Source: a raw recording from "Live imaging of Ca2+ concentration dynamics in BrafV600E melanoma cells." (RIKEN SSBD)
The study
The authors ask what triggers Ca2+ transients in mouse tumour cells, used as a proxy for prostaglandin E2 secretion. The archive holds intravital two-photon movies, cultured-cell recordings and whole-mouse bioluminescence.

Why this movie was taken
It is one of a set in which parental or Tbxa2r-knockout cells, in six dishes, were filmed in sequence as medium and then thromboxane receptor agonists were added. Here, serum-starved BrafV600E mouse melanoma cells lacking the thromboxane A2 receptor are given 10 nM I-BOP, an agonist of that receptor. The addition time is not recorded (inferred: around the start); a medium-only step was inferred 4 min before, with no washout recorded. Wide-field, 40x. Left: GCaMP6s in grey (brighter when cytosolic Ca2+ rises), fixed contrast, gamma 0.7. Right: dF/F of the same field, black (0) through red and yellow to white (1 or more). F is each pixel's 20th percentile over the movie, so a rise lasting throughout is hidden, while movement and focus shifts can appear as signal; field-wide brightness changes were subtracted. 19 frames, about 10 s apart (4 s exposure), 0 to 180 s; brief events may be missed. Binned, lightly smoothed; 0.568 µm per pixel.

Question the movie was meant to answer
Does cytosolic Ca2+ change in cells lacking the thromboxane A2 receptor during 10 nM I-BOP treatment, and if so, when and in which cells?

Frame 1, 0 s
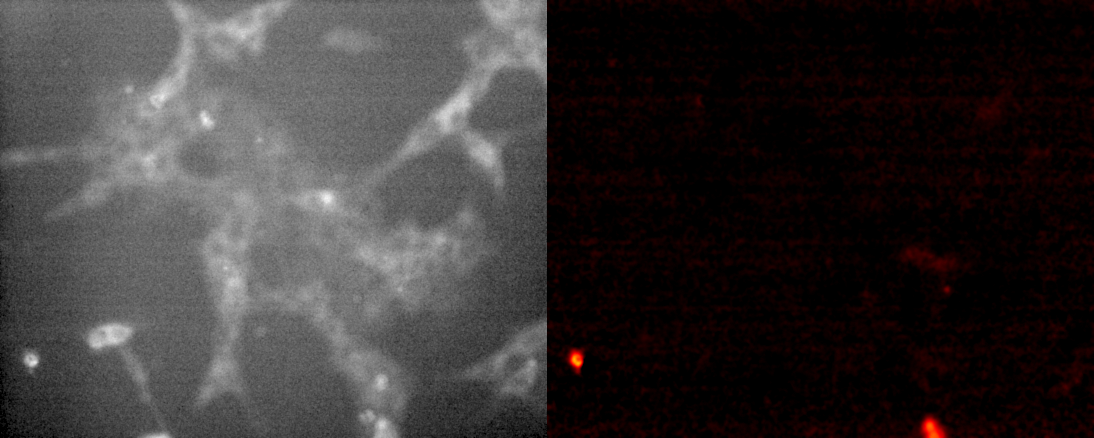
These melanoma cells carry GCaMP6s, which brightens when cytosolic Ca2+ binds its calmodulin domain. Driven by BrafV600E, they keep ERK signalling active even in serum-free medium; most are spread, with long processes touching neighbours in a loose network. In cells that have the thromboxane A2 receptor, I-BOP typically acts through Gq and phospholipase C: IP3 opens ER stores and Ca2+ rises within seconds to tens of seconds. Such a rise can activate cytosolic phospholipase A2, freeing arachidonic acid for prostaglandin E2 synthesis, hence its use as a proxy. Without the receptor, that route should be closed, so the experiment tests whether 10 nM I-BOP acts through any other target; spontaneous transients could still occur.

At this moment most of the network is near its own low level, with almost no dF/F along bodies and processes. Two spots are raised: a small, isolated round body, possibly a dying cell or fragment that could simply be drifting, and part of a cell in the clump at the lower edge, which may be in a Ca2+ transient. A broad cell in the central cluster is faintly raised. Because the addition time is unknown, none of these can yet be tied to I-BOP.

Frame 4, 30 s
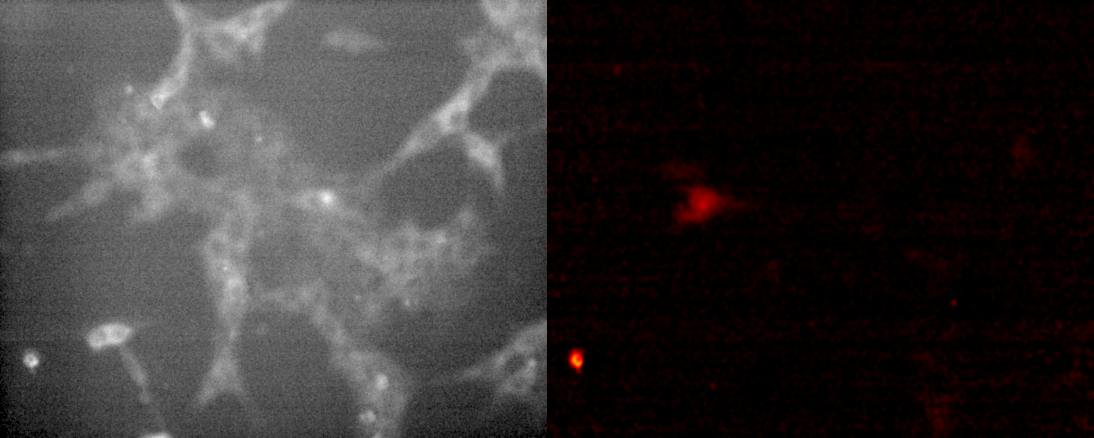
One cell at the lower side of the left-hand cluster enters a Ca2+ transient: GCaMP6s is faintly raised at 20 s and clearly brighter by 30 s, filling a body with short tapering extensions. Neighbouring outlines stay put, so a real Ca2+ rise is more likely than a focus shift. A weaker patch lies just above it, perhaps the same cell or an adjoining one; otherwise the cluster stays quiet.

In the lower-edge clump the signal falls by 10 s, returns at 20 s slightly farther in, then fades again. That fits repeated brief transients, in one cell or in two neighbours taking turns; 10 s sampling cannot separate these. The faint rise in the central cluster has mostly subsided.

Such scattered, unsynchronised activity is probably spontaneous, driven perhaps by IP3-dependent store release or local ATP, rather than a shared response to I-BOP. The isolated round body stays equally bright and in place, which argues against rapid drift but not against a dying cell.

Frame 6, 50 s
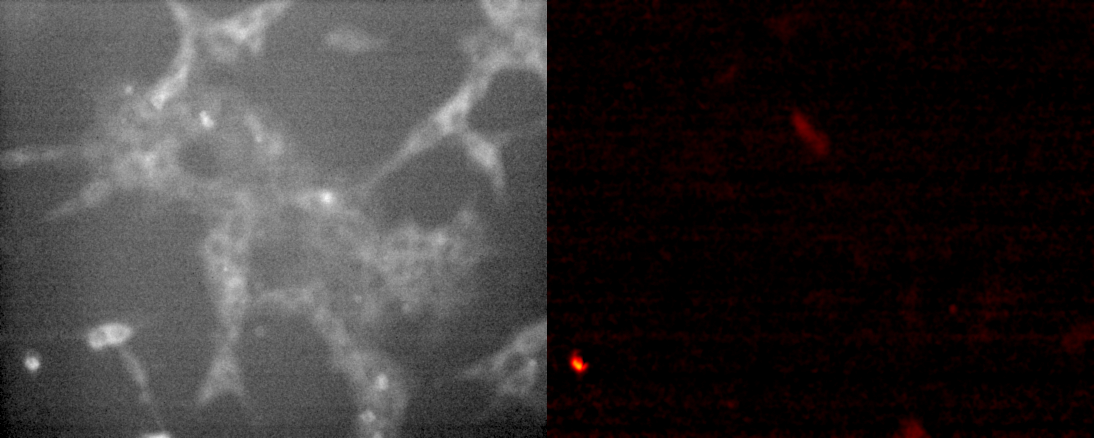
The transient in the left-hand cluster spreads or passes on, then ends. By 40 s the lower body has dimmed while the once weaker patch above it has brightened, together forming a crescent; by 50 s both are almost back to baseline. This fits a Ca2+ wave crossing one broad cell, or relay to a touching neighbour by ATP or gap junctions; the overlapping outlines cannot separate these. The fall within about 20 s suggests that pumps (probably SERCA and PMCA) clear the Ca2+.

At 50 s a different, slender cell on the upper right margin of this cluster brightens modestly along its length. The clump at the lower edge is also active again after a quiet 40 s, but at a new place: this rise lies about 10 µm to the side of the border cell that was raised at 0 s and does not match its outline. The clump therefore probably holds several neighbours firing in turn rather than one cell firing repeatedly. Most of the network stays at baseline, so cells are still firing separately, with no shared rise to suggest an I-BOP response.

The isolated round body has now shifted slightly, so movement may account for part of its signal.

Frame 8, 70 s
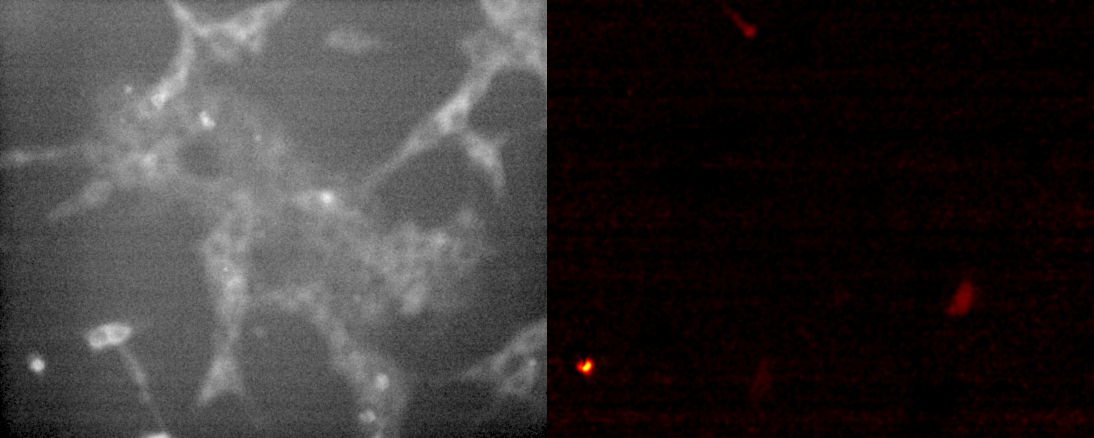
Ca2+ activity keeps moving from cell to cell without recruiting the network. The slender cell on the margin of the left-hand cluster stays raised at 60 s and is back to baseline by 70 s, so its transient lasted roughly 10 to 30 s, similar to the earlier one, and probably ended by the same pump-driven clearance. The lower-edge clump is quiet again by 60 s.

Meanwhile, a compact cell at the lower edge of the central cluster starts a transient at 60 s and is stronger at 70 s. It lies well away from the slender cell, with no clear wave between them, so independent store release is likelier than relay. At 70 s a thin process of the branched cell at the top border also brightens; this could be a local Ca2+ rise or slight movement of the process. A forked cell end below is barely raised.

With still no shared rise, nothing points to an I-BOP response. The isolated round body keeps shifting, so its dF/F now looks largely like drift.

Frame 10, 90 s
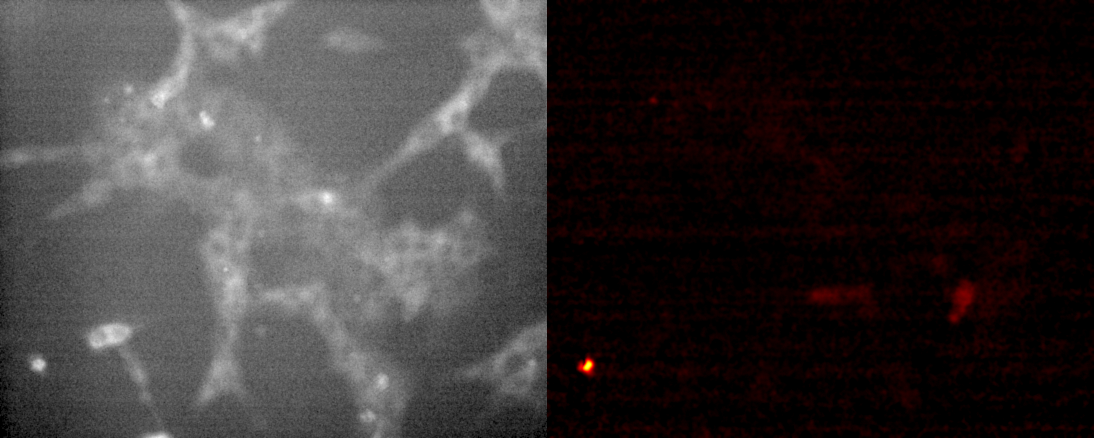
Individual cells keep starting and ending Ca2+ transients on their own schedules. The forked cell end that was barely raised at 70 s strengthens at 80 s and is back near baseline by 90 s, so the weak signal was probably the start of a real, brief transient. The process at the top border stays raised at 80 s and is quiet by 90 s; its 10 to 30 s lifetime resembles the cell-body transients, which slightly favours local Ca2+ over movement.

The compact cell of the central cluster has been raised since 60 s and is only slightly dimmer and patchier at 90 s. Continued store release or Ca2+ entry may be offsetting clearance there. Very faint patches beside it are too weak to call spread.

Meanwhile, the horizontal arm of the cell leading to the lower-edge clump brightens faintly at 80 s and clearly by 90 s, without its lower body following, so this rise is still local. Most cells remain quiet, again with no synchronous response attributable to I-BOP.

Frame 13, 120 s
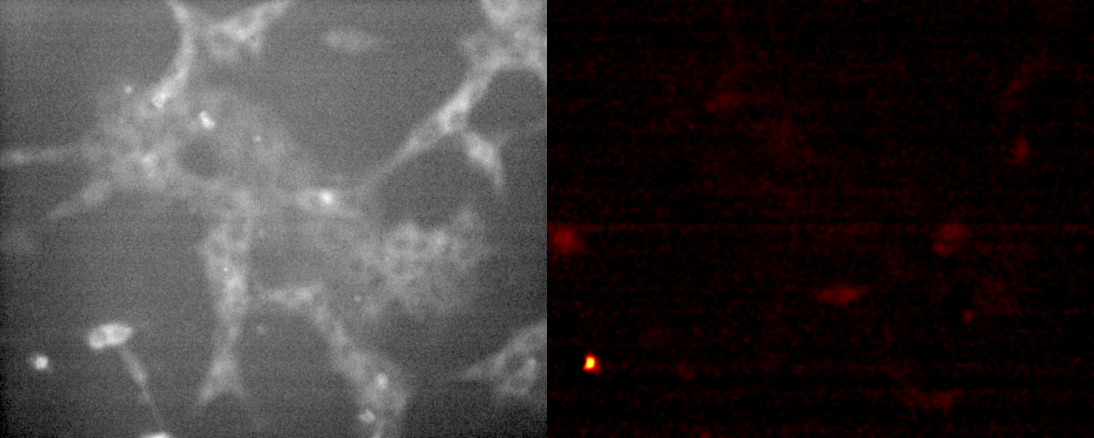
Transients keep turning over from cell to cell. The compact cell of the central cluster is about half as raised by 100 s and back near baseline by 110 s. Its rise, roughly 40 to 60 s long, outlasted the earlier transients, consistent with release or entry prolonging it until clearance won. The small bright spot left at its lower tip is not residual Ca2+ but a speck that was already there before the transient and is now drifting along the cluster's edge.

A broad, weak rise of about 7% runs along the upper right margin of the left-hand cluster at 100 s and fades by 120 s, around where the slender cell fired earlier. The central cluster's right margin also rises weakly at 100 s and fades, and a rounded area in its upper part brightens at 120 s. These weak rises partly overlap in time, but separate places make a single continuous wave unlikely, although relay cannot be excluded. A short lower branch of the upper-right branched cell is faintly raised from 110 s.

The horizontal arm peaks near 100 s and stays raised through 120 s while its lower body stays mostly quiet, so Ca2+ release or entry is probably sustained locally, or the arm is a separate cell. A faint rise at the lower-edge clump by 120 s is not clearly linked.

At the left border, a hazy patch appears at 120 s where no cell was distinct; it could be a dim cell firing or material drifting in. With most cells quiet, there is still no evidence of a shared I-BOP response.

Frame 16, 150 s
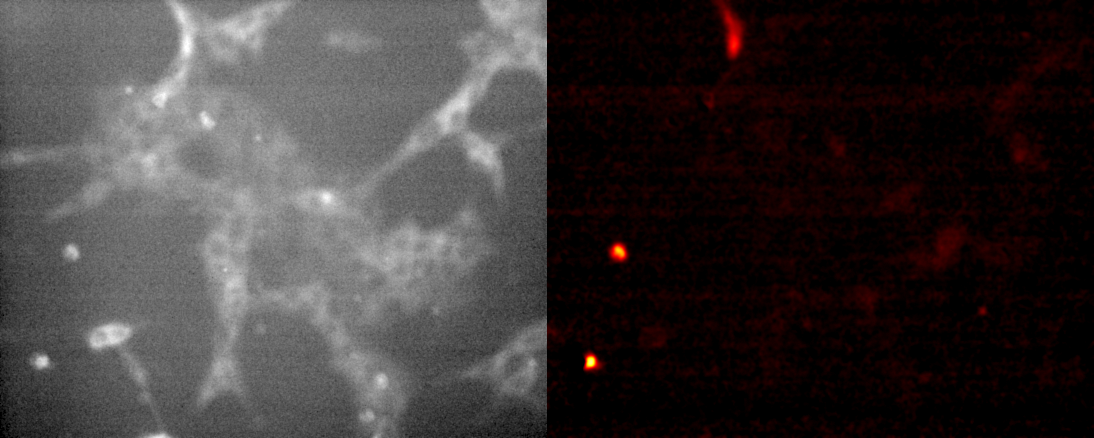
A cell in the upper part of the process between the left-hand cluster and the top border enters a Ca2+ transient. GCaMP6s rises together along at least 30 µm of the process at 130 s, then climbs to about 30% above baseline by 150 s while the outline holds, favouring real Ca2+ over movement. The rise stops abruptly partway down, with only a few per cent below that point, which probably marks where one cell ends against or over another. The base of the process, in the cluster, had been weakly raised for about 30 s and declines slightly as the upper part climbs. That order could reflect relay to a neighbour, but no front is seen crossing the gap, and Ca2+ could equally have risen within the upper cell or entered from beyond the field.

Elsewhere, the horizontal arm falls close to baseline by about 140 to 150 s and the lower-edge clump by 150 s, while the upper central cluster stays weakly raised. In the upper right, the branched cell's lower branch stays weakly raised and a fainter rise extends along its main arm. Activity remains local, again without a shared response to I-BOP.

The hazy patch at the left border was not a dim cell firing: it moves inward and sharpens into a compact round body, slowing but still moving about 4 µm in the last 10 s. This is probably a loose cell or fragment settling into focus, so its dF/F does not report a Ca2+ rise.

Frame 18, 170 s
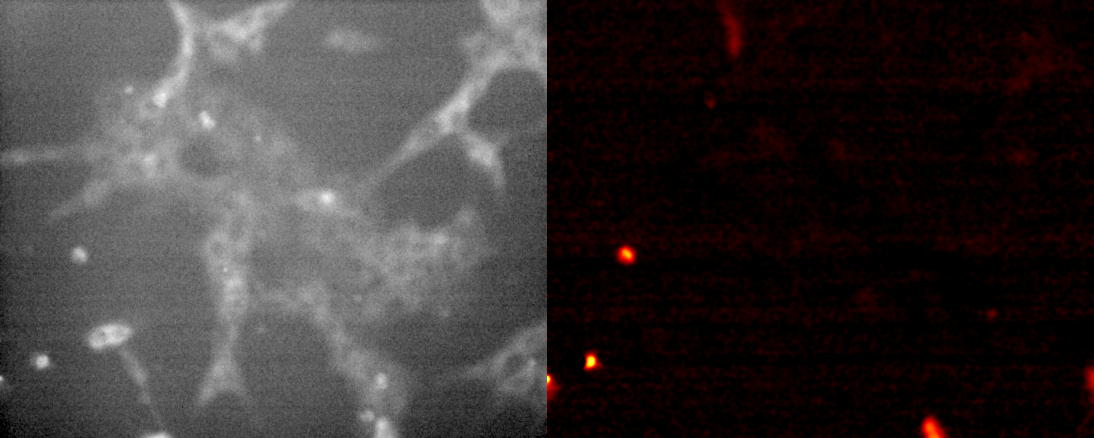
The cell at the border of the lower-edge clump enters a new Ca2+ transient. GCaMP6s brightens sharply there between 150 and 160 s and rises further by 170 s, without the rest of the clump following. The raised area has the same place and outline as at 0 s, so this is very probably the same cell firing again after more than two minutes near baseline, perhaps once its stores had refilled. The rises at 20 and 50 s had other outlines and lay to either side, so they probably belonged to neighbours.

The Ca2+ rise in the process at the top border holds through 160 s and fades clearly by 170 s, as clearance probably overtakes release. The weak signal in the upper central cluster is near baseline by 170 s. The branched cell in the upper right stays faintly raised, with its lower branch now falling. The network remains largely quiet, so nothing yet indicates a shared I-BOP response.

At 170 s a signal appears at the field edge beside the right-hand border cell, but one frame cannot establish a transient. A compact body also appears at the left border, probably drifting in like the earlier one, which is still creeping inward. The original isolated body has been still since about 130 s; because it ended up some 6 µm from where it began, its bright dF/F reflects that move rather than Ca2+.

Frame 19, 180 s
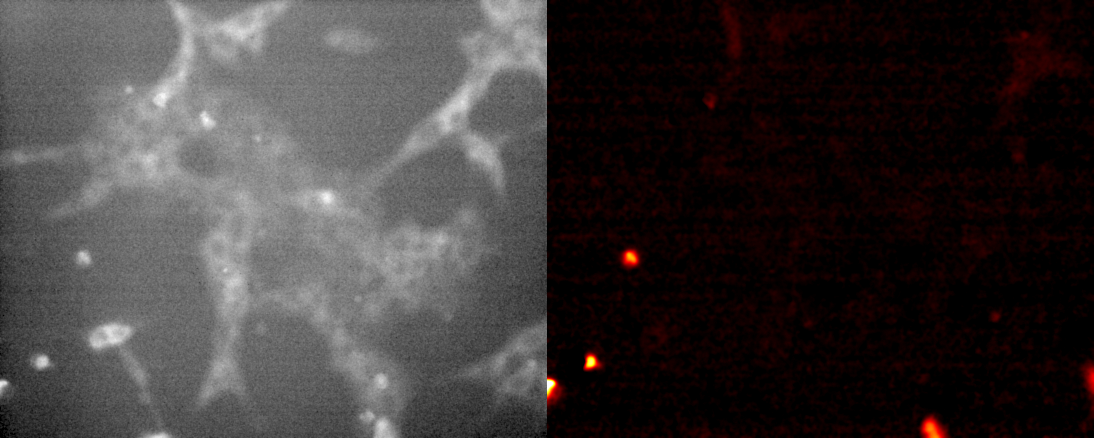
The cells end the recording as they began, with a few separate Ca2+ rises and no shared one. The cell at the border of the lower-edge clump stays raised at 180 s, so its transient has lasted at least about 20 s, with release or entry still matching clearance. The process at the top border keeps falling toward baseline. In the upper right, the branched cell has been faintly raised since about 120 s, and the rise, now about 6%, has spread up from its arm over the body; this may be a slow Ca2+ rise still developing, but the recording stops too soon to tell. The signal at the field edge beside the right-hand border cell persists, so a single-frame flicker is less likely, though it is cut off by the edge and could be something moving into view.

The body at the left border moves farther in, confirming drift, while the original isolated body stays where it settled.

Over 180 s, these receptor-lacking cells show sparse, asynchronous transients, probably spontaneous, and no detectable coordinated response to 10 nM I-BOP. Without the addition time, a response before filming or a rise lasting throughout remains possible, and attributing the quiet to receptor loss needs the parental cells.

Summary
These BrafV600E melanoma cells lack the thromboxane A2 receptor, so I-BOP should have no receptor-driven Gq–phospholipase C–IP3 route to Ca2+ stores. They still produce local Ca2+ transients, probably from spontaneous store release or local ATP, and pumps probably then clear the Ca2+. GCaMP6s shows a few sites rising at a time. In the lower-edge clump one border cell is raised at 0 s and again at 160–180 s, while different sites beside it rise at 20 s, 50 s and weakly at 120–140 s. The left-hand cluster fires at 20–40 s, passing the rise between adjoining areas, and a slender cell on its margin follows at 50–60 s. A compact cell in the central cluster is raised from 60 to about 100 s, a thin process at the top border and a forked cell end briefly at 70–80 s, and a horizontal arm from 80 to about 130 s. The process between the left-hand cluster and the top border brightens from 130 s, is strongest at 150–160 s and fades by 180 s; the upper-right branched cell is faintly raised from about 120 s to the end. Most of the network stays near baseline. The round bodies at the left move or drift in, so their dF/F is not reliable evidence of Ca2+.

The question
Partly. Cytosolic Ca2+ does change, but in scattered cells at different times: the slender cell at 50 s, the arm and compact cell at 90 s, the top-border process at 150 s, and the lower-edge cell at 0 and 160–180 s. No frame shows a shared rise: at most about 2.5% of the field exceeds 5% dF/F, so I see no coordinated response to 10 nM I-BOP. For scale, parental cells in another dish, given 500 nM after lower doses, rose together within about 20 s over a third of the field. That is a different dose and dish, and a second knockout dish at 10 nM grew more active after about 100 s, so crediting receptor loss needs parental cells at matched dose. The movie cannot show that I-BOP has no effect: its addition time is unknown, a rise lasting throughout would be hidden, brief events may be missed, and a change in transient frequency needs the medium-only recording. Bright spots from drifting bodies should not be counted.

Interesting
1. Ca2+ rises can have sharp limits. The horizontal arm is raised without the lower body, and the rise in the top-border process stops abruptly before the base, with no front crossing. Cell borders could explain both; clustered release sites or local entry are alternatives. Fairly sure of the pattern, unsure whether the limits are cell edges; test with a membrane label, faster confocal imaging and Ca2+-free medium.

2. The border cell of the lower-edge clump fires at least twice, with the same outline at 0 and 160–180 s, while rises at 20 and 50 s lie to either side. Refilling stores or ATP from active neighbours could set this rhythm. Fairly sure that one cell repeats, less that the other sites are separate cells; test with single-cell tracking over longer recordings, with apyrase or a store-operated entry blocker.

3. Transients last from about 10–30 s to 40–60 s. Longer ones may reflect continued entry or slower clearance. Whether they release more prostaglandin E2 is a guess: in kidney epithelial cells its discharge is switch-like, needing Ca2+ above a threshold, and also depends on ERK (PMC10945702), so peak height may matter more than duration. Sampling makes durations approximate; test with faster imaging, SERCA or entry inhibitors, and prostaglandin E2 measurement.

